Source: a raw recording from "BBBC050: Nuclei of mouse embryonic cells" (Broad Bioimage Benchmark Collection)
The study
A public benchmark for segmenting nuclei in 3D fluorescence time-lapses of 15 live early mouse embryos, a set imaged from the fertilized egg towards the blastocyst. Eleven embryos carry histone H2B-mRFP1 and four H2B-mCherry; "train" and "test" name these two sets, not treatments.

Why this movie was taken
It is one recording of that collection, not chosen for what it shows. One H2B-mRFP1 embryo, no recorded treatment or stimulus. Grey is H2B-mRFP1, which marks chromatin, including that of any polar bodies; cell outlines are not labelled. IX71 microscope, 20x oil lens. Each frame is a maximum projection of 51 planes 1.75 µm apart, so nuclei at different depths can overlap. 0.2 µm per pixel (0.8 µm raw, enlarged 4x); field 96 x 106 µm. 11 frames, 8 h 20 min apart, 0 to 83 h 20 min after imaging began (times inferred from file names and the 10 min acquisition interval); time since fertilization is unknown. Only every 50th stack is available, so divisions and movements can fall between frames and single nuclei cannot be tracked reliably. Light smoothing, fixed contrast, gamma 0.55 (brightest spots clip); no registration or bleaching correction.

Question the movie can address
How do the number, size, shape, brightness and arrangement of the labelled chromatin objects compare from frame to frame?

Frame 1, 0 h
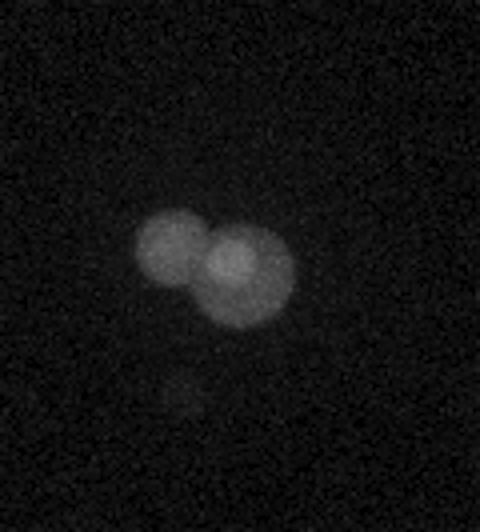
This is a mouse preimplantation embryo, apparently still a one-cell zygote. After fertilization, the egg's chromosomes and the sperm's chromosomes are enclosed in separate pronuclei, which replicate their DNA as they move together near the cell centre. In mouse zygotes they do not fuse into one nucleus; their envelopes break down and the two parental sets meet on the first mitotic spindle. Slow cleavages then partition the egg's cytoplasm into smaller cells, followed by compaction and blastocyst formation. H2B-mRFP1, built into nucleosomes, reports where chromatin is and how condensed it is, so the series can sample nuclear number, size and arrangement through these stages.

Now the zygote appears to be in interphase with its pronuclei apposed: two smooth, round nuclei, about 15 and 20 µm across, touch or overlap in projection, and their even, dim label indicates decondensed chromatin. The larger is probably paternal, as is usual in mouse, but the label cannot prove parentage. A brighter disc about 10 µm wide lies wholly within the outline of the larger pronucleus. It may be a nucleolar precursor body with histone in or around it: mouse pronuclei usually contain one large such body (PMC6101414), and another embryo of this set shows a similar disc centred in its larger pronucleus. Polar-body chromatin at another depth remains possible. A very faint patch farther away may be a polar body. No condensed chromosomes are visible, so the first mitosis has not visibly begun.

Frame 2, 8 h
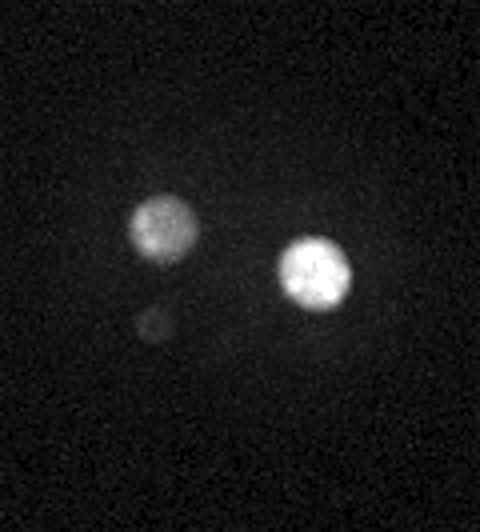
The zygote has most likely completed its first mitosis and become a two-cell embryo. Where two unequal pronuclei touched, two round nuclei of similar size, about 14 and 15 µm across, now lie roughly 31 µm apart in projection, as expected for one nucleus in each blastomere. The division itself fell between frames, and membranes are unlabelled. Both nuclei are in interphase, but their chromatin has become uneven, with brighter patches that may be heterochromatin gathering around nucleolar precursor bodies.

Both nuclei carry more H2B-mRFP1 signal than the pronuclei did, probably because the embryo keeps making and importing the fusion protein while chromatin is packed into smaller nuclei. One is much brighter than the other. Sister nuclei should hold similar DNA, so this could reflect depth, unequal reporter inheritance or overlapping polar-body chromatin.

The faint 7–8 µm body near the dimmer nucleus is probably a polar body. The bright disc seen over the larger pronucleus is no longer separately visible. A body inside a pronucleus would disperse when the envelope broke down, which fits a nucleolar precursor body, although a polar body hidden over the brighter nucleus is not excluded.

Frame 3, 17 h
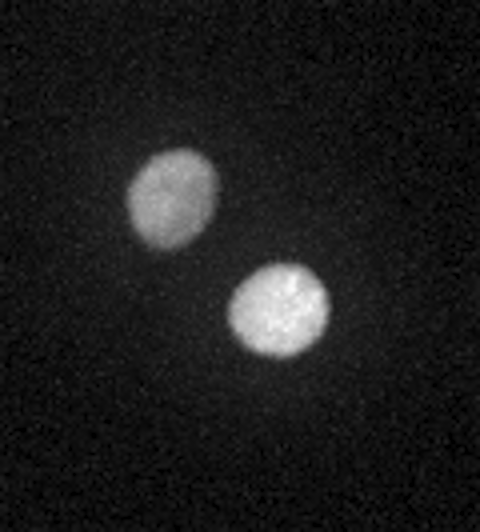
The embryo is most likely still at the two-cell stage, with each blastomere nucleus swelling during a long interphase. Both nuclei have grown from about 14–15 to 18–20 µm across, at least doubling in volume if they are near-spherical. Nuclear import and chromatin decompaction probably drive this growth, suggesting that the 8 h nuclei were earlier in the cycle. The broad bright patches have given way to finer, more even grain, and neither nucleus shows condensed chromosomes.

In other mouse embryos, two-cell blastomeres spend many hours in G2 and undergo the major wave of genome activation; this label cannot show transcription or cell-cycle phase directly.

The nuclei are also gaining histone: the dimmer one has become about a third brighter while it enlarged, so its total label has risen roughly threefold. New H2B-mRFP1, probably loaded as DNA replicates, has therefore outpaced dilution. The brighter nucleus has dimmed slightly per unit volume but still holds more label overall. It remains about 1.8 times as bright as its sister, and its persistence makes polar-body overlap a less likely explanation. The nuclei remain about 31 µm apart in projection but their axis has turned about 30°, probably through embryo rotation. The faint polar body is no longer distinguishable; its fate is unclear.

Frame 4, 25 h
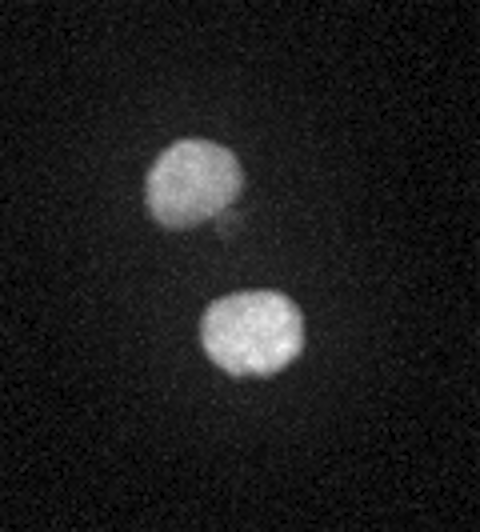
The embryo is still most likely at the two-cell stage, and its nuclei have largely stopped swelling. Both remain about 18–20 µm across, and their total label has also levelled off, so the growth seen by 17 h has reached a plateau. With two nuclei present in every frame since 8 h, this interphase has probably lasted at least 17 h. That fits the long G2 known from other mouse two-cell embryos, although H2B-mRFP1 cannot confirm the phase.

Both nuclei have become less regularly round, and the brighter one has a flattened side, a small notch and bright chromatin patches near its edge. This could be local heterochromatin or early condensation before mitosis, but no separate chromosomes are visible, so prophase is not established.

The brightness inequality persists but has narrowed, from about 1.8-fold to 1.5-fold. The embryo's axis has turned another 20° or so, but within the plane of projection and with the nuclei still about 32 µm apart, so this turn does not test depth: unequal reporter content, different depth or both remain possible. A faint 6 µm body beside the dimmer nucleus is probably a polar body, perhaps hidden at 17 h rather than lost.

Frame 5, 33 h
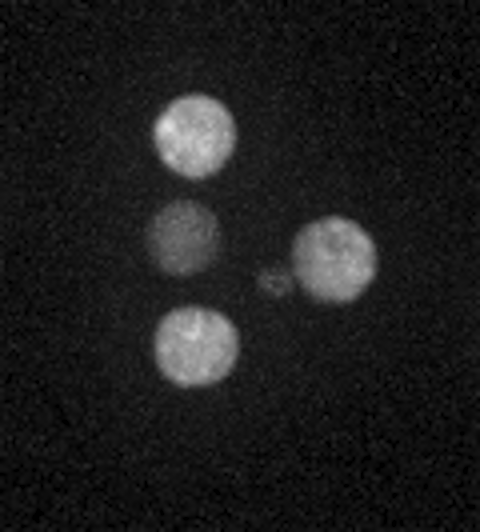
The embryo has most likely reached the four-cell stage: both blastomeres divided between frames, leaving four round nuclei where there were two. Each is about 15–17 µm across, smaller than the 18–20 µm parent nuclei, as expected when each daughter nucleus reforms around half the replicated chromatin. Fine grain, smooth outlines and no condensed chromosomes place all four in interphase. Bright patches in two are probably heterochromatin, and a darker area in a third may be a nucleolus excluding chromatin.

Three nuclei have roughly similar signal, while the fourth is much dimmer, slightly smaller and softer-edged. It probably lies deeper, as in a tetrahedral four-cell arrangement. This pattern is not the two-bright, two-dim split that simple inheritance of unequal reporter would predict, so depth probably contributes.

The 7 µm body near one nucleus has stayed small, which supports its identity as a polar body; its signal now looks ring-like.

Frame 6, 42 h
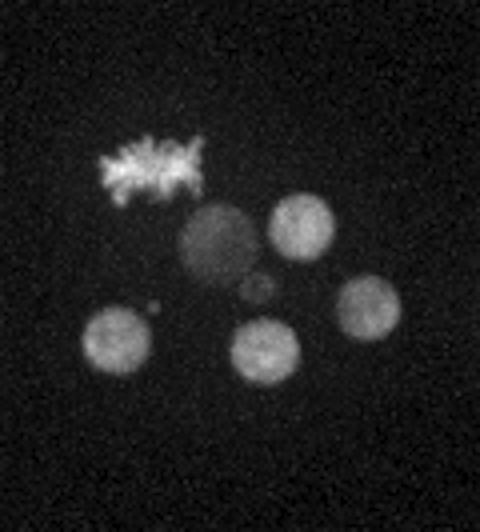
The embryo is moving from four cells toward eight, and its blastomeres are dividing out of step. The simplest count is six cells: two blastomeres have divided, giving four interphase nuclei about 13–14 µm across, roughly half the volume of the 33 h nuclei. A third is in mitosis, the first caught in this movie. Its condensed chromosomes form a ragged band about 20 µm long, with arms projecting from both sides and no central gap, suggesting late prometaphase or metaphase seen edge-on. Packing chromatin so tightly concentrates H2B-mRFP1, making this the brightest object.

The fourth blastomere probably has yet to divide: its dim nucleus remains large, about 16 µm. This is probably the dim nucleus from 33 h, although depth and low reporter content both remain possible. Such asynchrony is normal in mouse cleavage.

The 7 µm body persists, again fitting a polar body. A new 2–3 µm spot beside one daughter nucleus could be a micronucleus from a missegregated chromosome or a polar-body fragment.

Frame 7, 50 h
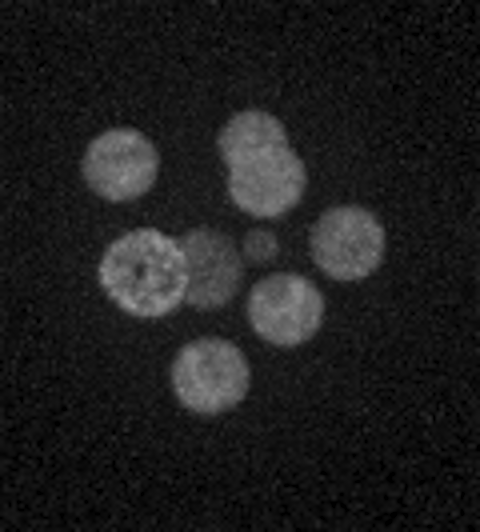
The embryo has most likely reached the eight-cell stage: eight nuclei are now visible, two overlapping in projection. The mitotic blastomere has finished dividing, since its chromosome band is gone and every nucleus is round again. Reaching eight would also imply that the lagging blastomere divided. However, two nuclei are too large to fit simply: a dim one about 16 µm across, as large as the lagging nucleus at 42 h, and a brighter one nearly 18 µm across. Either may be the undivided blastomere; one other nucleus would then need another origin, such as an early second division or having been hidden at 42 h.

Most nuclei are about 15 µm wide, larger and dimmer than the 13–14 µm daughters at 42 h. Their total label has hardly changed, so interphase swelling alone can account for the diluted H2B-mRFP1.

The 18 µm nucleus has coarse bright clumps, a bright rim and a dark hole, probably a nucleolus. It is about 1.6 times the volume of most others at similar brightness, so it carries more histone, as expected for fully replicated or undivided chromatin. This suggests chromatin condensing in early prophase, though no separate chromosomes are resolved.

The 7 µm probable polar body persists; the small spot is no longer visible, so its identity stays open.

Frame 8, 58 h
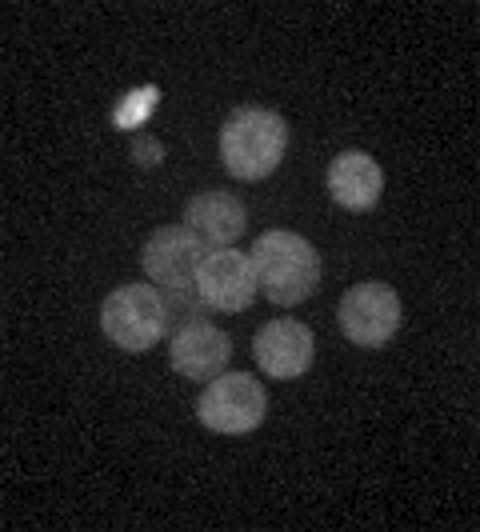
The embryo is moving from about eight cells toward sixteen, and again its blastomeres are out of step. About 12 interphase nuclei are distinguishable, one mostly hidden beneath its neighbours, alongside one intensely condensed chromatin mass. Most nuclei are now 12–13 µm across, down from about 15 µm, and carry roughly half the label each had at 50 h, as expected after another round of division. Two remain about 14–15 µm and may belong to undivided cells, although one could be two overlapping nuclei. The coarse-clumped nucleus from 50 h is gone, consistent with it having been in prophase and since divided, or having become the condensed mass.

The condensed mass, about 11 by 6 µm, is probably a pyknotic or abnormally condensed nucleus. It is only about half as long as the 42 h mitotic band, has a smooth outline with one small bud and no chromosome arms, and holds about as much label as one interphase nucleus rather than the roughly doubled content expected of a metaphase plate. A small plate seen edge-on cannot be excluded. It lies at the periphery.

Several nuclei now overlap in the middle of the group. In other mouse embryos this round produces the first inner cells, but projection cannot show whether these are internal. The faint 7 µm body beside the condensed mass is probably the polar body, displaced outward in projection.

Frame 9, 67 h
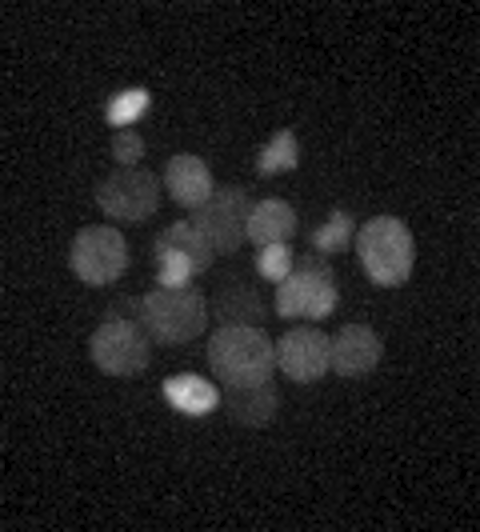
The embryo is passing through the sixteen-cell range, its cells dividing out of step: about 16–17 interphase nuclei are distinguishable, up from about 12, along with several condensed bodies. Many nuclei are now only 10–12 µm across, as further division predicts, while those near 13 µm may belong to cells that have not yet divided.

Two ragged chromatin masses of similar size lie about 19 µm apart, both elongated across the line joining them. They are probably sister chromosome sets in late anaphase or telophase. Two compact 7 µm bodies, about 20 µm apart, hold equal amounts of label and are also elongated across their joining line, so they could be another late pair, though pyknosis is possible. A bright 11 by 8 µm oval may be a mitotic plate or a dying nucleus.

The condensed mass beside the probable polar body persists, which weighs further against metaphase, normally far shorter than 8 h. A pyknotic nucleus or arrested mitosis fits better. It is unlikely to be polar-body chromatin: it holds roughly nine times the label of the neighbouring probable polar body, and no comparably bright free body was seen before 58 h. More dim, overlapping nuclei suggest cells stacked in depth, but no blastocyst cavity can be inferred.

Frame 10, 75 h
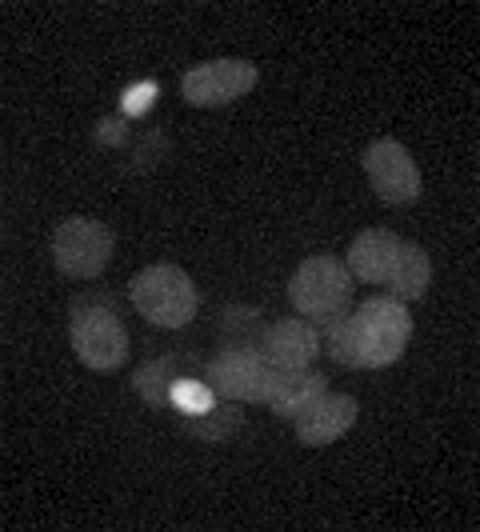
The embryo is probably becoming a blastocyst, with a fluid-filled cavity opening inside it. A nucleus-free area roughly 35 by 28 µm has appeared where many nuclei lay at 67 h, and the nuclear array has widened from about 69 to 77 µm. In other mouse embryos, tight-junction-sealed trophectoderm pumps sodium inward and water follows. Two rim nuclei beside the gap are elongated, about 15 by 9 µm, fitting stretched trophectoderm; the crowded nuclei on one side may include the inner cell mass, though H2B-mRFP1 shows neither fate nor cavity fluid.

About 18–19 interphase nuclei are distinguishable, with overlap limiting the count. Both suspected mitotic pairs have gone, supporting late division over pyknosis for the 7 µm pair. Many nuclei are 11–13 µm and dimmer, consistent with histone shared out by division and diluted by reswelling; bleaching should contribute little, because the bright oval has not lost signal.

That oval persists, slightly smaller, so a normal mitotic plate now looks unlikely. The condensed mass by the probable polar body has lasted at least 17 h; either body could be pyknotic.

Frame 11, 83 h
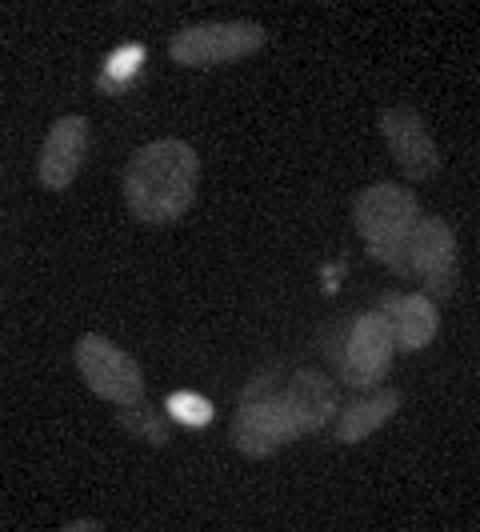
The embryo is now most likely an expanding blastocyst: its nuclei form a ring about 84–87 µm across, up from roughly 77 µm. The inferred cavity has probably kept filling and stretching its outer cells. Rim nuclei support this: one is now about 19 by 8 µm, and others about 15–17 by 9 µm. A large, dim 15–17 µm nucleus inside the ring is probably flattened trophectoderm seen face-on, above or below the cavity.

Crowded nuclei along one side probably include the inner cell mass, though lineage remains unmarked. About 16 interphase nuclei are distinguishable; overlap prevents treating the lower count as loss. Another chromatin object, cut by the field edge, lies well outside the ring and may not belong to this embryo. No clear mitotic figures are present.

A new cluster of 2–3 µm chromatin specks lies beside the crowded side. Together they hold only about a fifth to a third of the label of one nucleus, so they could be remnants of a fragmented, apoptotic nucleus, as occurs in other mouse blastocysts (PMC8085119), or micronuclei. The two compact bodies persist, spanning at least 25 h beside the probable polar body and 17 h for the oval, favouring arrested or dead chromatin over normal mitosis.

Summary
A mouse embryo divides its egg cytoplasm among ever more cells, then builds an epithelium around a fluid-filled cavity. H2B-mRFP1 shows only the chromatin, so stages are inferred from nuclei. At 0 h two apposed pronuclei indicate a zygote. By 8 h it had two nuclei, which swelled and gained histone label by 17 h and were still in interphase at 25 h, fitting the long two-cell G2 known from other embryos. Four nuclei were present at 33 h. Cleavage then became visibly asynchronous: at 42 h one blastomere was in mitosis, two had probably divided and one probably had not. About eight nuclei at 50 h became about 12 at 58 h and 16–17, with probable late mitotic pairs, at 67 h. At 75 h a nucleus-free space opened, and by 83 h nuclei, several elongated, ringed it. Trophectoderm pumping ions inward, with water following, probably expanded this cavity. Some chromatin stayed condensed for many hours, suggesting that not every cell contributed.

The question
The movie answers this partly: clearly for the early frames and broad trends, less so for late counts. Interphase nuclei rose from two (0–25 h) to four, about five plus a mitosis, eight, 12, then roughly 16–19 (67–83 h), where overlap limits counting and an object cut by the field edge at 83 h may not belong to the embryo. Typical widths fell from 18–20 µm at 25 h to 10–13 µm at 67 h, with swelling between divisions. Nuclei were mostly round until 75–83 h, when rim nuclei elongated and the cluster became a ring. Label per nucleus rose to 17 h, then fell at successive divisions, while condensed chromatin stayed brightest. The oval body kept its signal from 67 to 83 h, so bleaching explains little of the late dimming; depth, overlap and clipping at 8 h still limit exact comparison.

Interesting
1. Two condensed bodies persist, one beside the probable polar body (58–83 h) and an oval one (67–83 h). They could be arrested mitoses or dying cells excluded from the epithelium. Condensed polar-body chromatin is unlikely for the first, which held about ten times the label of the probable polar body. Persistence is fairly certain, though identity between frames is inferred; another embryo of this set also keeps smooth condensed bodies among its nuclei. The 10-minute stacks, with membrane, phospho-histone H3 and cleaved-caspase-3 staining, would separate these.

2. The probable blastocyst shows only about 16 nuclei at 83 h, clearly fewer than another embryo of this set that also formed a ring by 75–83 h. Cavitation may tolerate a low cell number: mouse embryos with two of four blastomeres destroyed can still form blastocysts, with about 60% of the usual cells (PMC10718535). Arrest may have reduced the count here. Confidence is low because nuclei are hidden. Full 3D counts and CDX2/SOX2 staining, in several embryos, would test it.

3. A cluster of 2–3 µm specks appears at 83 h beside the crowded nuclei. It may be the remains of an apoptotic nucleus or a group of micronuclei, since it holds only a fraction of one nucleus's label; its link to the small 42 h spot is speculative. Confidence is low for the cause. Backtracking, caspase staining and single-cell karyotyping would help.

